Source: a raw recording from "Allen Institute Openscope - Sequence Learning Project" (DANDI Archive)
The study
Awake head-fixed mice on a wheel passively watch three 2 s natural clips (A, B, C) while two-photon imaging covers four visual areas at two depths each. Random-order sessions with grey screen come before and after training on A-B-C. The collection asks whether cortical neurons come to predict a learned sequence, and whether areas share this.

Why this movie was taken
A random-order session with no earlier training on record, 62 min in. Male mouse 683238, 99 days, Cux2-CreERT2;Camk2a-tTA;Ai93: GCaMP6f in upper-layer excitatory neurons (brighter when a cell fires). V1, 265 µm deep, one plane. Left: fluorescence, fixed contrast. Right: dF/F against each pixel's clip median, 0% black to +65% white; flickering speckle is noise. Pixels 1.2 µm; 142 frames, 0-59.32 s, about 0.42 s apart, each averaging 4 raw frames, so fast timing is blurred. Motion-corrected by the authors. Running speed 0 throughout. Onsets (s): A 8.8, 10.8, 42.9, 54.9; B 4.8, 18.8, 22.8, 28.8, 32.8, 34.8, 36.8, 38.8, 44.9, 52.9; C -1.2, 0.8, 24.8, 48.9, 58.9 (58.8 in caption); grey otherwise.

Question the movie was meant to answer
Which cells, if any, change brightness, when, and is there any relation to the clips or grey screen?

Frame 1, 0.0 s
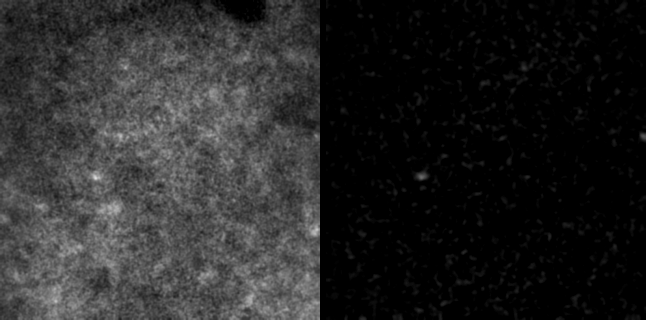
This is a sheet of excitatory neurons in the upper layers of an awake mouse's primary visual cortex, at a depth probably near the layer 2/3 to layer 4 border. These cells receive visual drive relayed from the thalamus, along with input from neighbouring and higher areas. When a cell spikes, calcium enters and binds GCaMP6f, which brightens within tens to hundreds of milliseconds and fades more slowly, so a flash reports recent spiking, usually a burst. In other work such cells fire sparsely, each preferring particular image features. The experiment asks whether they come to predict a learned sequence; this untrained, random-order session can only give the baseline.

At this moment clip C is 1.2 s into its run and the mouse is stationary. Most of the population is near its resting level, with only noise-like speckle in the dF/F view. One compact source left of centre is clearly above its median and matches a bright spot in the fluorescence, so a neuron, or possibly a process of one, was probably active just before or during this frame. A second, smaller source is raised at the right edge. A single frame cannot tie either to clip C. The diffuse glow between cells is probably labelled neuropil, and the sharp dark gap at the top is probably a blood vessel.

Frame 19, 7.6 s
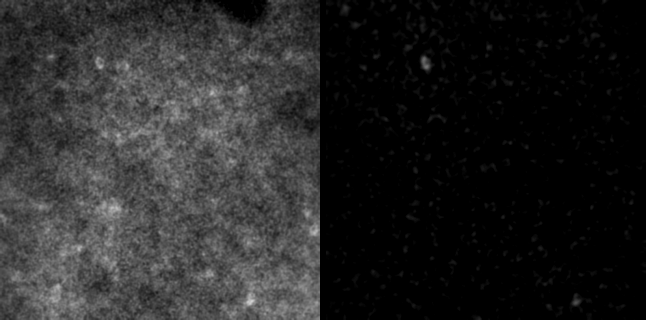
Different neurons fired bursts at different points around the second C clip, then most went quiet in the grey that followed. A strong lower-right cell was already bright before this showing began, and a left-of-centre pair had started to brighten, so these bursts at least began in the preceding C. Half a second into C they were still bright, with weaker neighbours joining. At 0.9 s a new set fired: a cell near the top, two above centre and one at the left edge. By 1.7 s a second cell near the top had taken over, and the lower-right cell had dimmed and brightened again, which requires new spikes. This would fit cells tuned to different image features as the scene changes, but one presentation cannot separate that from spontaneous firing.

A second into grey, the second top cell and the lower-right cell were dim, probably reflecting residual calcium. Clip B at 0.2 s found the sheet quiet. Background dF/F peaked 1.1 to 1.5 s in, when a right-side cell fired, and at 1.9 s the lower-right cell burst strongly again. Background had also risen during C, probably from neuropil input, though screen light or slight focus shifts could contribute; it was low during C at 0.0 s. Now, in grey, a dim ring-shaped cell at upper left is active, its dark centre consistent with a nucleus that excludes GCaMP6f. Clips are therefore not required for firing.

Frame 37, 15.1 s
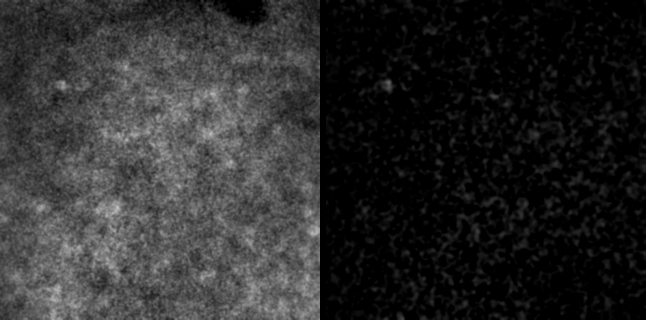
Clip A, shown twice in a row, coincided with a changing set of strong bursts. At A's onset no cell stood out. A cell near the upper right was firing by 0.5 s in and very bright at 1.3 s, with weaker cells at upper and lower left. At 0.6 s into the repeat it still glowed, and two cells in the lower half were bright, the left one having burst already as one clip gave way to the next. At 1.8 s a different group was active: cells at upper left, one with a thin process probably filled by its own calcium, and three in the centre and lower right.

The upper-right cell had dimmed by 1.0 s into the repeat and was then dark, so its late, strong burst did not recur. One upper-left cell, a neighbour of the cell with the process, did fire 1.3 to 1.4 s into both showings, a possible repeatable response. The cell with the process fired only in the second.

In grey the bursts subsided, but the cell with the process is dimly active again now, probably from new firing. Background dF/F is also raised, so my earlier clips-only pattern does not hold.

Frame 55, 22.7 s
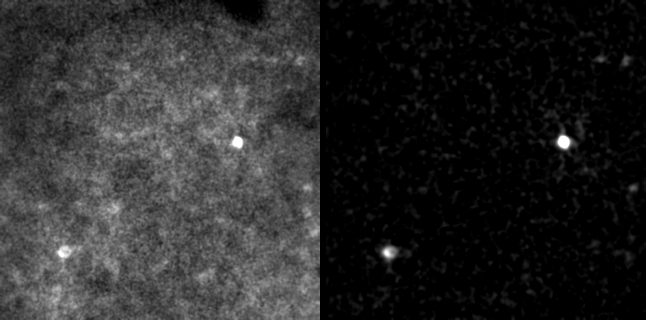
Much of the strong firing in this stretch came in grey, so it is probably spontaneous or internally driven cortical activity, but one cell burst late in B. A neuron right of centre had burst by 3.2 s into grey, dimmed to background by 4.9 s, fired again 0.3 s before B and is bursting once more now, 1.9 s into the next grey. A source at the right edge rose with the first of these bursts and weakly with the last, which hints at shared input or coincidence. A cell above centre also burst at 17.7 s, leaving a faint, probably residual, glow at B onset.

Early in B the right-of-centre cell showed only fading calcium. At 1.4 s in, background dF/F reached its highest level so far, and dim sources appeared at the left edge and lower right. By 1.8 s the background had fallen and an upper-left cell had burst strongly. This cell was weakly active late in the previous B, but also fired in both A clips, so any preference is not for B alone. The sheet fell quiet within 0.5 s of grey.

A ring-shaped lower-left cell is active now too. B starts in 0.1 s, but clip order is random and the right-of-centre cell has also burst well before a clip, so anticipation is not supported, and averaging could blur the onset.

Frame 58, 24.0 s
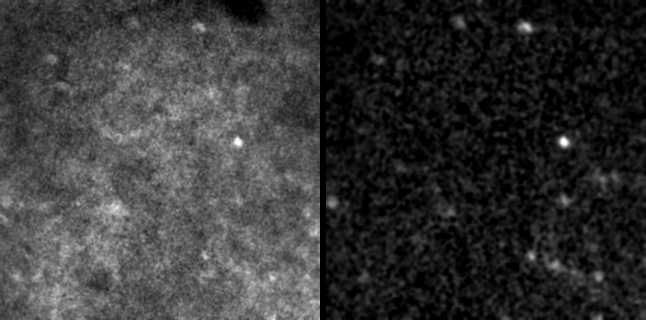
Clip B again recruits many weakly active sites rather than one strong burst. The population is quietest 0.3 s in, then background dF/F and several dim sources rise by 0.8 s and further by 1.2 s, now. Two sites near the top, one at the left edge and a slanting row at lower right are raised; the row could be separate cells or stretches of one dendrite. Both earlier B showings also rose after a quiet start to a peak at 1.1 to 1.5 s, and the same left-edge site was raised in the last. A right-side site that fired 1.5 s into the first B is also starting to brighten. This is a good hint of a repeatable clip response, perhaps to features from the middle of the clip onward; the background rise in grey at 15.1 s was much smaller.

The two cells that burst in grey are fading through B. The lower-left one fell most of the way within 0.4 s, as calcium cleared. The right-of-centre cell shrinks slowly and stays bright after 1.3 s, whereas its previous burst had gone by then, so it probably fired more spikes or kept firing into B.

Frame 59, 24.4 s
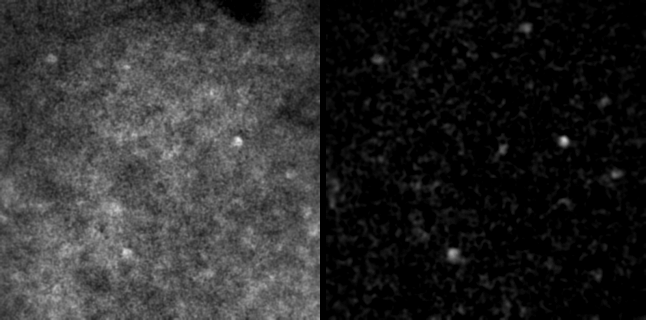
The broad, weak activity seen during clip B has collapsed while the clip is still running, 1.6 s in, and a few separate neurons now carry the signal. Background dF/F fell within one 0.4 s step, and the slanting lower-right row and the left-edge site nearly vanished with it. Such a quick, joint fall fits brief, weak calcium entry driven by shared input, or one dendrite in the row's case, though a slight focus shift could contribute. In the last B the background likewise fell within one step, between 1.4 and 1.8 s, so the timing of this short rise and fall is roughly repeatable.

The cells that remain also repeat. One below centre has newly brightened in both views, so it probably fired a burst since the last frame; it was weakly active 1.8 s into the last B. A compact right-side cell has brightened too, as it did 1.5 s into the first B, and the upper-left cell that burst late in the last B is modestly raised. A dim central source is new. Stable timing with varying strength would fit cells driven by late features of the clip. The right-of-centre cell keeps fading and the brighter top cell has dimmed, probably as calcium clears.

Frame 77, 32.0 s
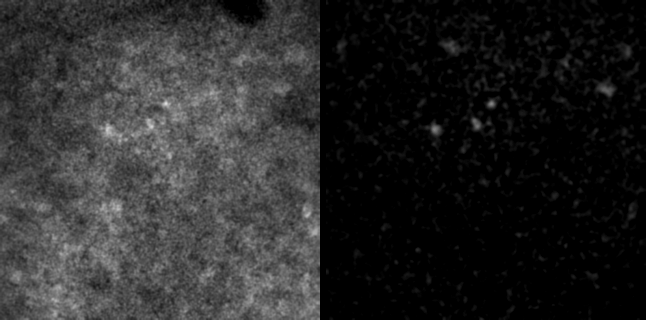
Clip C coincides with the strongest firing of this stretch, with membership changing as it runs. At 0.9 s in, cells at upper left, above centre and toward the right edge are bright. Two of those above centre also fired 0.9 s into the earlier C, though they were silent between. A lower-right cell that lit up 1.7 s into that C is strong from 0.9 to 1.3 s in this one. These matches are a good hint of a repeatable response, though still only two showings. By 0.1 s after C ends, the upper-left cell is still bright, most others have dimmed, and a very bright cell left of centre has just appeared, probably having fired as the clip ended.

The sheet is nearly silent 1.4 s into grey. Clip B then re-fires the upper-left cell 0.6 s in, so it is not selective for one clip. Background dF/F peaks at 1.1 s and is low by 1.9 s, as in previous Bs. A weak lower-right cell at 1.5 s was also active 1.4 s into the B at 18.8 s.

Now, 1.2 s into grey, three weak cells near the centre and diffuse upper-right sites are active, probably spontaneously.

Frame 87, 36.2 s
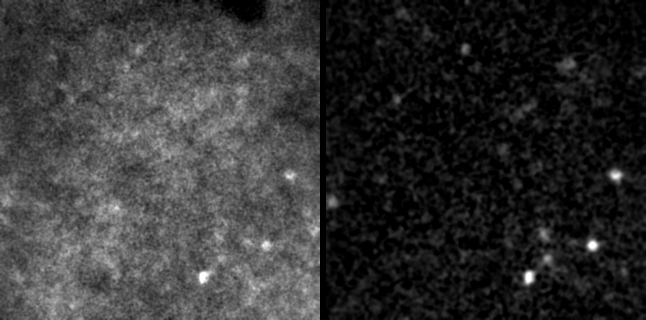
The population now repeats much of its response to clip B, though individual burst sizes vary. At 1.3 s into the first B, and now at 1.4 s into an immediate repeat, background dF/F is raised and the same three dim sites are active: near the top, at upper right and at lower right. At 1.7 s into the first B, separate cells at upper left, left of centre and toward the upper right edge burst, as background fell. Between these times, 0.5 s into the repeat, the sheet was almost silent. The left-edge site is raised as it was near 20 and 24 s; shared visual input late in the clip is probable.

Three bright cells, two at lower right and one nearer the right edge, fired within the last 0.4 s and stand out in both views. The one nearer the right edge also fired 1.5 to 1.6 s into the Bs that began at 4.8 and 22.8 s, and one at lower right fired 1.4 to 1.5 s into those at 18.8 and 28.8 s. Both were weak or silent in the first B here. They therefore keep their time in the clip but vary in strength, perhaps gated by internal state.

A left-of-centre cell brightened in grey, peaked just before B onset and faded through its first half second. With random clip order, this is probably spontaneous rather than anticipation.

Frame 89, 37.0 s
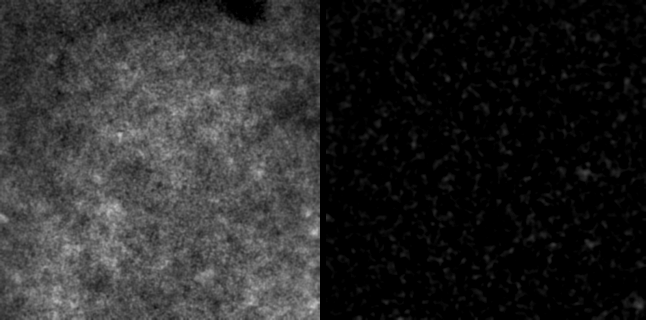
The population switches off late in clip B, and is almost silent 0.2 s into the third B in a row. Background dF/F drops by 1.8 s into the clip, then drops again across the clip change. Earlier B showings followed a similar course, raised at about 1.2 to 1.5 s and low by 1.6 to 1.9 s, so shared visual drive that ends with late clip content is now more probable. Quiet starts to B also recur, although visual delay, GCaMP6f rise time and averaging would hide a rapid onset response.

The three bright cells on the right lose about half or more of their signal within 0.4 s and are at or near background by now, as expected if each fired a brief burst and then cleared its calcium. The two weak lower-right sites dimmed less during that first step, so they probably kept firing until near the clip's end. At 1.8 s, sites at upper left, below centre and at the left edge brighten modestly. All three were also raised 1.8 s into the B at 18.8 s, so the clip seems to hand activity from one recurring set of cells to another before the silence.

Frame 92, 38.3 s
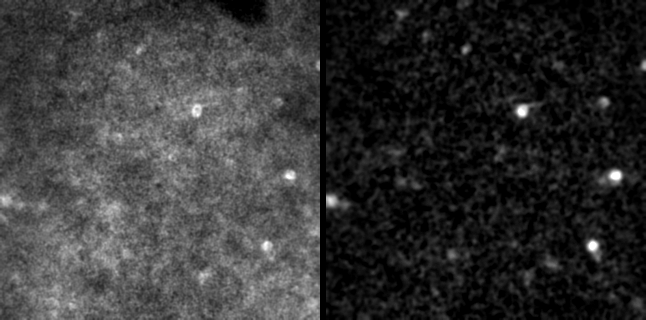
The late-B response returns on the third consecutive showing, this time with much stronger single-cell firing. The sheet stays nearly silent to 0.6 s into the clip. By 1.1 s a small cell near the top has burst and a left-edge pair is weakly active, while background dF/F is still low. The top cell is the site that was weakly active in both previous Bs. Within the next 0.4 s the background rises across the sheet, the left-edge site strengthens, and three other cells become very bright: one above centre, one toward the right edge and one at lower right. The top cell meanwhile loses about half of its signal, so its burst was probably brief.

The above-centre cell shows a dark nucleus and a thin process, probably a dendrite filled by spike-driven calcium; it was nearly silent in the last B. The cells toward the right edge and at lower right are the same two that burst 1.4 s into that B. Their return at the same moment, with the raised background and the left-edge site, strengthens the case for shared visual drive. The low background at 1.1 s suggests its timing varies a little.

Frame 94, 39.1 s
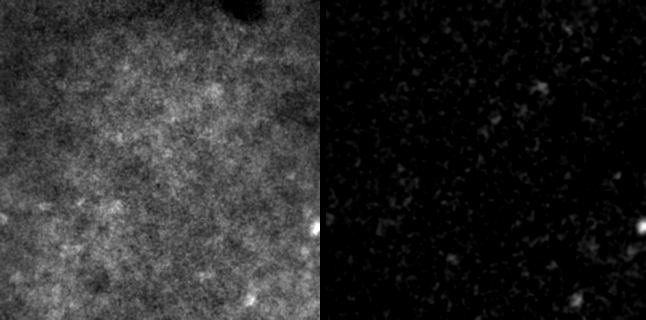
The late-B response passes to a second set of neurons before it collapses, and the sheet is again almost silent 0.3 s into the fourth B in a row. By 1.9 s into the third B, the three bright cells have lost about half or more of their signal, probably as calcium clears after brief bursts. At the same moment a cell at the right edge and one near the lower right have newly fired. Both also fired 1.9 s into the first B of the movie. The below-centre cell has strengthened and a left-edge cell has brightened, as both did at 1.8 s in the last B. Neurons preferring the clip's final content are therefore probable, though each joins only some showings.

Background dF/F falls modestly late in the clip, then sharply across the clip change, a little later than in earlier showings. Only the right-edge cell stays bright; it probably fired a larger burst or kept firing toward the clip's end, while the lower-right cell is already fading. The recurring trough fits drive ending with late B content, though a slight focus shift could deepen it.

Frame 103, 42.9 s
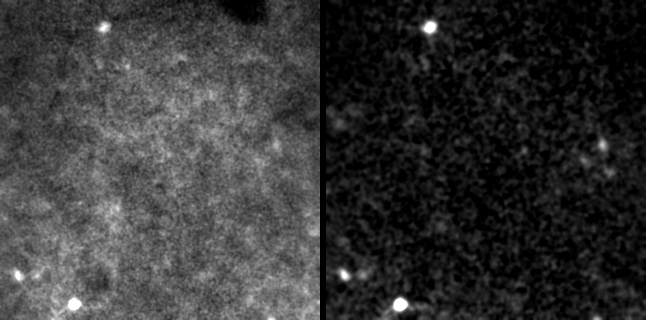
The fourth B ends with a smaller shared rise, yet several of the same neurons repeat, and firing then continues in grey. The sheet is nearly silent 0.7 s into the clip. Background dF/F peaks modestly at 1.2 s. By 1.6 s the left-edge site is active again and the right-side cell has burst for the third B in a row, both at their usual moment. An upper-left cell is very bright and stays so to the clip's end; it is the cell that burst 1.8 s into the B at 18.8 s. At 2.0 s the lower-right and right-edge cells are raised again, as they were at the end of the last B. These repeats support shared late drive, with burst size varying from cell to cell.

In grey, small groups take turns. The upper-left cell is still bright 0.4 s in but fades by 0.9 s, as cells left of centre and at lower right become active. A lower-left pair appears at 1.3 s, and one member has strengthened by now while the other has dimmed. Two very bright cells join, one near the top and one at the bottom left with thin, probably dendritic, processes.

A is only starting, too recently for most visual drive, so these bursts probably began in grey, although averaging blurs the boundary. No cell stood out at the first A's onset, so spontaneous activity is likelier than anticipation. Background is also raised in grey, so that rise is not specific to B.

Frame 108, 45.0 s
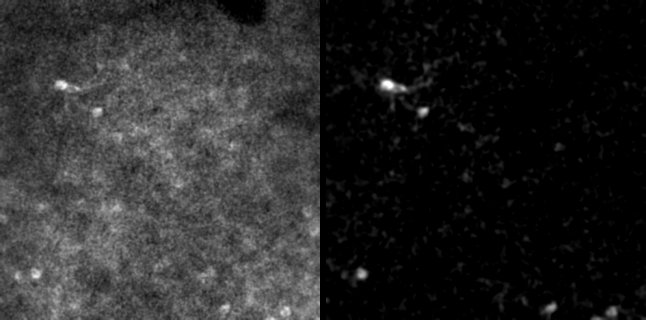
Clip A coincides with two waves of firing over fading bursts from the grey. By 0.4 s in, a central cell is bright, with weaker cells near the top and at upper right, the first prominent early firing in an A clip. Most of that has faded by 0.9 s. Background dF/F, already raised at onset, stays high to 1.3 s, when scattered cells fire at lower left, lower centre and upper left, before a sharp fall. The lower-left pair swaps dominance: one member dims as its neighbour bursts, so they are probably separate cells with different drive.

The top cell fades by 0.9 s and the bottom-left cell by 1.3 s, as calcium clears.

Now, 0.1 s into B, an upper-left cell faint at 1.7 s is very bright, with a thin, probably dendritic process. It was already brightening before B, so it probably fired late in A. This is the cell with a process that was active 1.8 s into the second A, a hint of a repeatable late-A response, although it was silent in the first A. The strong upper-right burst of the first A did not recur.

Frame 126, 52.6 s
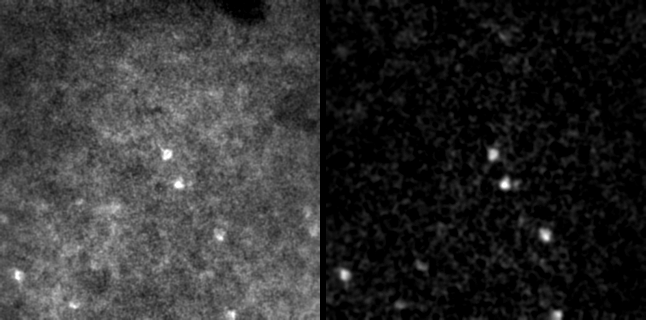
The late-B response appears again, and clip C then brings a weak early response followed by strong late bursts. At 1.4 s into B, background dF/F is raised, diffuse upper-right sites are active, and strong cells stand out at right, lower right and bottom left. By 1.8 s the background has fallen, while the recurring below-centre and left-edge cells burst strongly, the former its largest yet. The upper-left cell has faded to a dim ring, consistent with residual calcium around a nucleus that excludes GCaMP6f. The lower-left pair swaps dominance again. By 0.6 s into grey nearly all of this has cleared.

At 0.7 s into C the cell just above centre that fired at 0.9 s in both earlier complete Cs is active again, though more weakly, and it has been silent in every B, A and grey between. That is a repeatable, C-locked response. Only a few dim sites are raised at 1.2 s, but by 1.6 s background has risen and cells right of centre, at the bottom edge and at the left edge are very bright. A compact upper-left cell joins as the clip ends. These late bursts did not appear in the earlier Cs.

Now, 1.7 s into grey, the upper-left cell is dark and a central cell has strengthened since 0.4 s, joined by cells above it, at lower right and at lower left. B follows in 0.3 s, but random order and similar earlier grey bursts favour spontaneous firing over anticipation.

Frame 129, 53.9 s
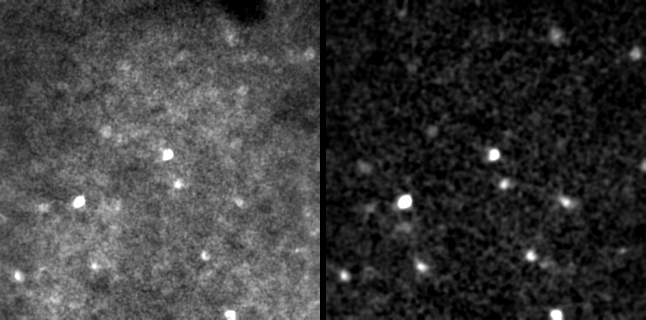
Clip B arrives on top of continuing grey-period bursts, and neurons already active before it fire again during it. By 0.1 s into B, the lower-right cell and the lower of the central pair have dimmed as calcium clears, while a left-side cell appears too early to be easily credited to the clip. By 0.5 s the upper central cell has brightened and a new cell left of centre is bright. By now, 1.0 s in, that new cell is still very bright, the lower central and bottom-edge cells have rebounded, which requires new spikes, and separate cells at lower left and lower right have joined. A right-side cell, rising since 0.5 s, was also bright from 0.5 to 1.4 s into the previous B.

Background dF/F starts higher than at earlier B onsets and reaches its highest level so far now, with weak sites near the top and at upper right. The rise itself is much like earlier B showings, which supports shared visual drive from mid-clip onward. However, the near-silence I described about 0.5 s into B is not a fixed feature: individual cells can fire strongly then, perhaps because ongoing cortical activity differs.

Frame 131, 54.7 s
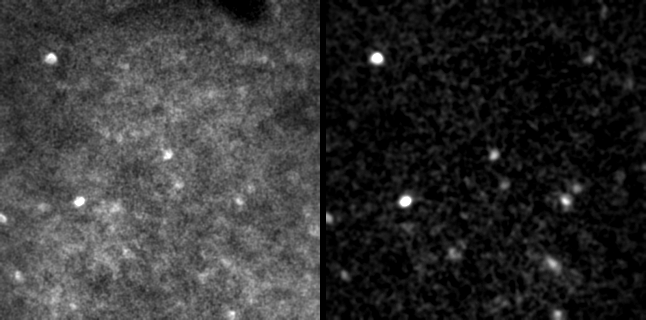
The late-B response follows its familiar course: different neurons take turns while shared activity peaks and collapses before the clip ends. Background dF/F stays raised 1.4 s into B, then drops by now, 1.8 s in, matching earlier showings and fitting shared visual drive that ends with late B content.

The lower-left cell and a compact lower-right cell lose most of their signal within 0.4 s, so their bursts were brief. The central pair and bottom-edge cell fade more gradually, while the left-of-centre cell stays very bright, probably from a larger burst or continued firing. An upper-right cell and another at lower right appear at 1.4 s and have largely cleared now. So has the recurring right-side cell, which fired at 1.4 s; it has now done so 1.4 to 1.6 s into six of ten Bs, and in no A, C or grey seen so far.

The upper-left cell, faint at 1.4 s, has since burst strongly, and the left-edge and below-centre cells have joined. All three also fired late in earlier Bs, the upper-left one most strongly at 20.6 and 40.8 s. It has fired in A and C too, so preference for B alone is not supported for that cell. The cell that was bright after A at 45.0 s is a separate neighbour.

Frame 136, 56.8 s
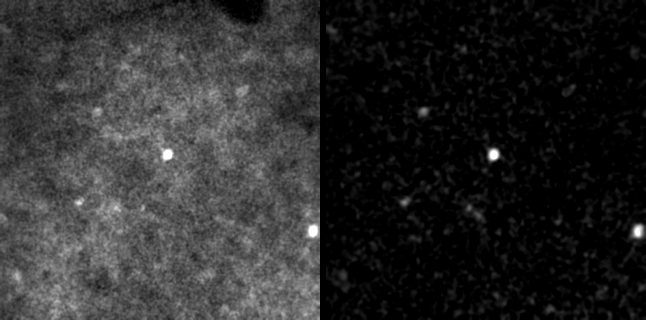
Clip A coincides with renewed firing in a few neurons, with no clear broad response. The bursts left from B mostly fade through the first 0.6 s. The upper central and left-of-centre cells then brighten again by 1.1 s, which requires new spikes. The left-of-centre cell fades afterwards, but the central cell dips slightly and is very bright again now, so it probably fired at least two bursts. This cell was also active in the preceding grey and in B, so its firing is not specific to A and may reflect ongoing excitability as much as the image.

At 1.9 s into A, a right-edge cell is very bright, having been dark 0.4 s earlier, so it fired a strong burst late in the clip.

The upper-left cell that burst in B only decays through A, to near background by 1.5 s. Its neighbour with the thin process, which fired late in two earlier A clips, stays dark, so any late-A response there is unreliable. Background dF/F is raised at 0.2 s but stays lower from 0.6 s on, unlike the previous A, in which it stayed high to 1.3 s.

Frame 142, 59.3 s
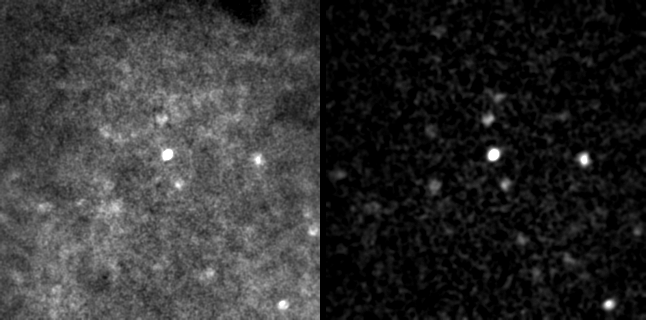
The central neurons keep firing strongly after clip A ends, which further separates their activity from the images. The upper central cell, already bursting late in A, stays very bright through grey and shows a thin process at 0.7 to 1.2 s, probably a dendrite filled by spike-driven calcium. Its lower neighbour bursts from 0.3 s into grey and then fades. A cell above them bursts at 1.6 s as the right-edge cell clears its calcium.

At C onset a right-side cell is already brightening, too early for most visual drive, so its burst probably began in grey, although averaging blurs this. By 0.4 s into C it is brighter, a bottom-right cell has newly fired, and background dF/F is raised, as it was 0.5 s into an earlier C. The lower-right cell active then was a different one. The cell above centre that fired in all three complete Cs did so at 0.7 to 0.9 s, later than this movie reaches.

Over this minute, shared activity from mid to late B is the broadest clip relation, and a few cells repeat at fixed times in B or C. Most other strong bursts are variable and also occur in grey, with no evidence of anticipation.

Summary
Upper-layer excitatory neurons in V1 receive thalamic, local and higher-area input, and calcium entering with their spikes brightens GCaMP6f. In this stationary, untrained mouse, sparse neurons burst against a mostly quiet sheet, then faded over about 0.4 to 2 s as calcium cleared. Early C and A showings coincided with changing groups of cells (1 to 3 s, 10 to 13 s), but strong firing also came in grey (17.7, 22.7 s). During all ten B clips, weak activity across the sheet rose to a mid-clip peak, and it usually fell before the end (24.0 to 24.4 s). Four consecutive Bs (32.8 to 40.8 s) showed this well: a quiet start, shared activity with bursts by 36.2 and 38.3 s, then collapse. The fourth rise was smaller, but several of the same cells fired. Firing continued in grey up to 42.9 s, and A followed with two waves. C brought strong late bursts at 50.5 s. From 52.6 s a central pair was repeatedly active through grey, B and A, and its upper member was still very bright at 59.3 s, early in C.

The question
Yes, in part. Many separate neurons change brightness at different times, and some follow the clips. The broadest relation is the shared rise at about 1.0 to 1.5 s into B and its fall. Single cells repeat with it. A right-side cell fired 1.4 to 1.6 s into six of ten Bs (6.3, 24.4, 36.2, 38.3, 40.4, 54.3 s) and in no A, complete C or grey. A below-centre cell fired at 1.6 to 1.9 s in six Bs, and only weakly once in A. An upper-left cell fired late in seven Bs, but also in A and C. A cell above centre fired 0.7 to 0.9 s into all three complete Cs (1.7, 25.7, 49.6 s) and at no other time. Their timing was steady while burst size varied, as in other V1 work, where neurons respond to natural movies sparsely, in well-timed but stochastic episodes [PMC8397750]. In another V1 recording from this mouse nine days later, after training, background also peaked 1.3 s into B and had fallen by 1.7 s. No cell repeated convincingly to A. Many strong bursts are not clip-locked, and grey bursts (22.7, 42.9, 52.6 s) show clips are not required. Bursts before clips do not show anticipation, since order was random. With ten Bs but only four As, three complete Cs and slow sampling, selectivity of individual cells remains provisional.

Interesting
First, the central pair was active repeatedly from 52.6 to 59.3 s, across grey and different clips. This could be a temporary rise in excitability or shared input. I am confident of the activity, but not the cause. Correlating the pair over the whole session with pupil size and face movement, then recording membrane potential, would test this.

Second, neighbouring lower-left cells swapped dominance at about 43 to 44 s and again near 46 s. They could have different tuning or compete through inhibition, which is a guess from few events. Many clip repeats would reveal tuning; stimulating one cell while recording the other would test competition.

Third, the sheet was often quiet early in B, even during back-to-back showings (37.0, 39.1 s), then activity passed from one recurring set of cells at about 1.5 s to another near the clip's end. The early level was about the same as in grey, so weak early image drive or indicator delay would suffice, without active suppression at the cut. The recurrence is secure, the mechanism is not. Showing B with its segments reordered, with faster imaging or electrophysiology, would show whether the cells follow particular images.

